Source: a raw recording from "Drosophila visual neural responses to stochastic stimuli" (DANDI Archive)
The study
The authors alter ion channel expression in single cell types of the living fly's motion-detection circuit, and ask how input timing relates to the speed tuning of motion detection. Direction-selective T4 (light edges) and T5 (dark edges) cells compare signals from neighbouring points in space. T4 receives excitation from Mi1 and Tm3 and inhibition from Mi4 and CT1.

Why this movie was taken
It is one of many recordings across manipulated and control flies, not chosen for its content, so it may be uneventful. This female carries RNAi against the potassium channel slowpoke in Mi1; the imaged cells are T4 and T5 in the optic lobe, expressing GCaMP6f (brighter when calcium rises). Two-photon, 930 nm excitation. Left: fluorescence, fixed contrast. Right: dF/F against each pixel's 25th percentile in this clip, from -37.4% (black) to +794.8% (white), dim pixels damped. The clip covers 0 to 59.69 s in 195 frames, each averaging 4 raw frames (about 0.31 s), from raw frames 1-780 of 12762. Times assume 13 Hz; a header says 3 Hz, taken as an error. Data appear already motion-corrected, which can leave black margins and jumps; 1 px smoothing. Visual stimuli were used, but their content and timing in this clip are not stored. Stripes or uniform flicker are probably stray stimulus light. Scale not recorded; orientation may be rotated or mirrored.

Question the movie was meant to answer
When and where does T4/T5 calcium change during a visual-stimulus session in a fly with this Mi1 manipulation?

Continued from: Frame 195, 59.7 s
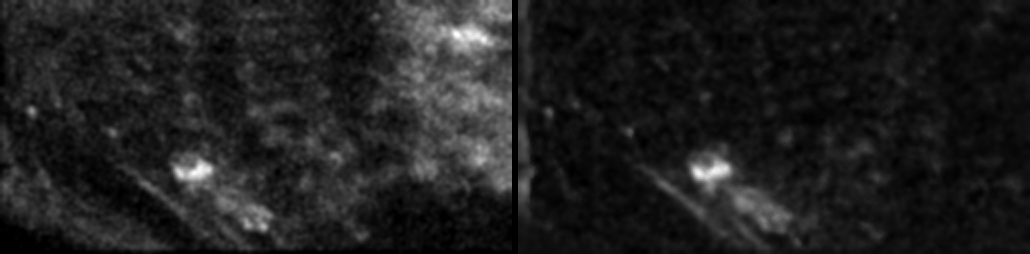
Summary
In other work, T4 compares excitation from Mi1 and Tm3 with inhibition from Mi4 and CT1 at neighbouring points, so it responds to light edges moving one way; T5 does this for dark edges. Reducing slowpoke in Mi1 could reshape one fast input to T4.

Here the labelled neurites were quiet except when calcium waves crossed them. The waves ran inward from the lower margin at 9.8-13.8 s and, more weakly, 23.1-25.2 s, then back toward that margin at 32.6-36 s and, more weakly, 45.2-47.7 s. A new inward wave began at 59.1 s, repeating the first 48 s later. Each site was above half its peak for about 0.6 s. A slower group at the outer edge followed the third wave, at 36.6-40 s. The bright neuropil kept its pattern throughout, so focus drift doesn't explain the waves.

Background light, probably from the stimulus screen, rose during the first, third and fifth waves and fell during the second and fourth. Between waves it was steady, bright or dim, and the cells were silent.

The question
The movie answers much of this. T4/T5 calcium changes as local waves at about 10, 23, 33, 45 and 59 s, along strips between the outer edge and the bright neuropil. Moving edges are the likely cause: the waves travel steadily, reverse direction, repeat, and occur at similar times in another knockdown fly and a genetic control. A third knockdown fly shared the background cycle but hardly responded. Light edges, and so mainly T4, probably drove waves one, three and five, and dark edges, mainly T5, waves two and four. That rests on stray light, because the stimulus record is missing. The movie doesn't show what the Mi1 knockdown changes.

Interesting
First, the two inward waves shared one strip and the two returning waves shared its neighbour, whichever way the light changed, while a further strip nearer the bright neuropil answered both directions. The first two could be adjacent lobula plate layers where T4 and T5 with one preferred direction meet (PMC5582866), and the last a compartment with mixed subtypes. I am confident of the strips, less so of the anatomy. Edges in four directions, with a layer marker, would test it.

Second, light-edge waves lit about twice the area of dark-edge waves or more here and in a second knockdown fly, but not in one genetic control. Slower repolarisation of Mi1 might enlarge T4's response. My confidence is low, with so few flies and different planes; light and dark edges at several speeds in matched groups would decide.

Third, the outer-edge lobes stayed above half their peak for about 1.5 s, over twice as long as the neurites. They could be cell bodies clearing calcium slowly, or neurites seeing the edge for longer. My confidence is low; z-stacks with a nuclear marker and faster imaging would test it.

